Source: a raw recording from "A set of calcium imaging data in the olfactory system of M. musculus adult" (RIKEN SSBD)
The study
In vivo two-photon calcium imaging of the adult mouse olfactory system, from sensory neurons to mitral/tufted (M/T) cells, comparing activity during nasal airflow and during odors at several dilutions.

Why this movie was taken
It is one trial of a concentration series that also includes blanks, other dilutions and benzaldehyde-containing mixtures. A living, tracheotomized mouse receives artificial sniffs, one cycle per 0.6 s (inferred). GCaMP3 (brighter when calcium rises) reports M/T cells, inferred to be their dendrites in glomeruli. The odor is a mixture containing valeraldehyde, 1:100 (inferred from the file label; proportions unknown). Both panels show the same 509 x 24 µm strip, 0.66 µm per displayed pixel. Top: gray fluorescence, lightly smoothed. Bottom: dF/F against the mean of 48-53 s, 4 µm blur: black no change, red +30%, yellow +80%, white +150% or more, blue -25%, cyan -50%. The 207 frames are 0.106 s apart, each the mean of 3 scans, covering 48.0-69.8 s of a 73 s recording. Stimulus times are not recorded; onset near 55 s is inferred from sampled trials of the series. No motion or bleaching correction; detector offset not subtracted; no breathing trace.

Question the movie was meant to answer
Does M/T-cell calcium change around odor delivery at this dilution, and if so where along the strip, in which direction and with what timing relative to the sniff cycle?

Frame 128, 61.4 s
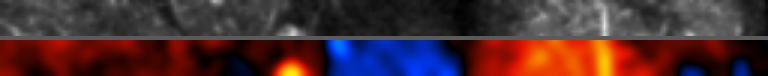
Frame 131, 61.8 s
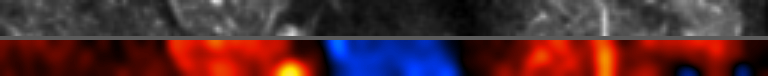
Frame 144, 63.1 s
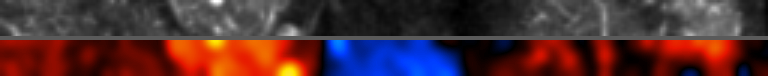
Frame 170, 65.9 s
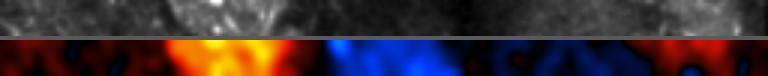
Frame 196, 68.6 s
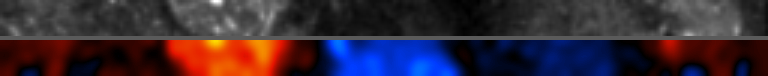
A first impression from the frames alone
The first-excited territory rebounds after the odor has probably ended and stays high. Seen: calcium falls in a sniff-paced staircase to lows of 2-4% above baseline at about 61.4 s, then grows with each sniff to 28, 45 and 56%, reaches about 60% and still averages 50% at 69.8 s. The rebound begins when the bursts beyond the gap stop and when dilute sister trials collapse, and it keeps odor-advanced timing. After the most dilute odors this territory hardly rebounds. Inference: falling odor may return over-adapted or blocked receptors to their effective range, so the territory reports the declining tail of a strong odor; release from inhibition is the alternative. The plateau lasts at least 6 s, which is long for simple release from inhibition unless drive persists.

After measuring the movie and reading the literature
Strong-smell response returns after the odor probably stops
In one mouse, a patch of the smell-processing brain region faded during each of two strong odor trials and brightened again around the time the odor probably ended, perhaps because leftover odor had thinned enough to drive it, although no one measured the odor.

Not tested: odor at the nostril, sensory-axon activity and repeats of any dilution. No mechanism is shown.

Seen. In the 1:100 trial the first-excited territory peaks at 99%, decays sniff by sniff to troughs of 2-5% near 61 s, then climbs to 60% and still averages 48% at 68-69.9 s. By one criterion it rebounds in 2 of 2 concentrated trials, 0 of 2 dilute trials and 0 of 1 blank, in 10 of 10 sub-regions each time. The lasting plateau is 1 of 2: the 1:300 trial peaks at 80% and is back at its pre-rebound level by 66.5-69.9 s. One mouse, one trial per condition, odor mixed up with dilution.

Processing. Strip excerpt, averaging, blur and fixed baseline leave the blank and neighbouring territories without such a rise. Drift is about 0.7 um. A slight late sharpness change leaves a small axial shift possible, but it would have to brighten this territory alone.

Against residual odor. In the main trial the timing advance grows to 173 ms, beyond anything during odor, sniff amplitude halves, and the middle territory stays at -25%. Retracing the dose curve predicts the reverse. A reference territory returned to -1 ms, so this is not clock drift. The blank has its own transients at 55.3-61.5 s, so flow or contamination may change at offset.

For residual odor. Dilute responses and the late territory in concentrated trials all fall just after 61 s, so odor probably ended then. Just before offset the level is ordered inversely with strength: 15, 41 and 55-56%. After both concentrated odors timing stays odor-like; after the dilute ones it returns to, or close to, airflow timing. In the 1:300 trial the advance shrinks as the response fades and the middle territory recovers, as clearing predicts.

Cause of suppression. The first reader's over-adapted or blocked receptors are untested, and the retained sniff oscillation counts against complete block. The rebound follows the late territory's decline by one sniff in 2 of 2 trials, which fits release from inhibition; but that territory is stronger in the trial with weaker suppression. Release and residual odor are compatible.

Literature. Nearest opened is PMC11908152: sensitive mitral/tufted glomeruli respond less at high dose, attributed to inhibition. Glomerular off-responses and decrement-sensitive cells are known. What may be left is the post-offset return with odor-like timing, in two trials. The source paper could not be opened (a check has no text) and may plot it.

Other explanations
The first two concern the cause of suppression and can both be true alongside residual odor.
1. Inhibition from other glomeruli, released at offset: about 45% as the main cause of suppression. For: B rises one sniff after D starts to fall in 2 of 2 trials; B keeps its sniff burst at the low point. Against D as sole source: at 60-61.3 s D is larger in Bzmix 300 (98% against 70%), yet B is less suppressed.
2. Over-adapted or blocked sensory neurons, the first reader's inference: about 30%. For: slow staircase, inverse dose order. Against: sniff modulation is kept (10%). No axon data: untested.
3. Mixture antagonism with faster loss of an antagonist: about 10%, untested.
4. Intrinsic OFF or post-inhibitory rebound without odor: about 15%. Against: odor-advanced timing and, in 1 trial, at least 8 s duration. The unexplained late timing and tonic plateau in the main trial keep it alive.
5. Odor continuing unchanged past 62 s: about 5%. Against: the shared offset.
6. Motion, axial shift or display artefact: under 5%.
7. Trial state or carry-over between trials: not excluded with n = 1 per condition.

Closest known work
Nearest: PMC11908152 (opened by passages). Mitral/tufted glomeruli in awake mice; nearly half rise then fall with concentration, the more sensitive ones more so, explained by intra- and interglomerular inhibition. Same: a territory responding less at high dose. Differs: scored during odor; no post-odor rebound in the passages read; they say the drop is not rapid adaptation, whereas here it develops over about 5 s. Left as possibly new: the return after probable offset with odor-like sniff timing, in 2 trials of one mouse.

PMC3578271 (opened by passages): OFF juxtaglomerular cells (3%) and OFF glomerular regions (2%). Same: calcium rise at offset. Differs: described as transient; here an ON response is suppressed and returns.

PMC6397952 (opened by passages): some M/T cells respond to concentration decrements. Differs: two-fold steps over single sniffs, spikes.

PMC12236928 (opened by passages): M/T cells of a glomerulus suppressed for more than 180 ms, attributed to inhibition from other glomeruli. Supports rival 1 in principle.

PMC7198493 (opened by passages): olfactory neurons lacking OMP silenced by sustained depolarization. Supports rival 2 in principle; different preparation.

PMC7335155 (opened by passages): antagonism in sensory neurons; no rebound in the passages read. PMC4585128 (opened by passages): habituation after 30 s of odor, opposite in sign. PMC5890244 and PMC6597857 (opened by passages): no offset rebound in the passages read.

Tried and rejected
Drift, duplicated frames, saturation and map mismatch, sub-region heterogeneity and sharpness: none explains the rebound; a small axial shift remains possible. First phase analysis with a fixed 0.6 s period drifted by tens of ms; replaced by a 0.5982 s clock fitted to the blank. Region A in the main movie, back at -1 ms by 66.5-69.9 s, shows that the late -173 ms in B is not clock drift. Return to airflow timing after Varmix 1:8100 is the control that the method can see that state. D as sole inhibitor is disfavoured by amplitude order. All searches were used; a related sensory-neuron inhibition paper recalled from memory was not found.

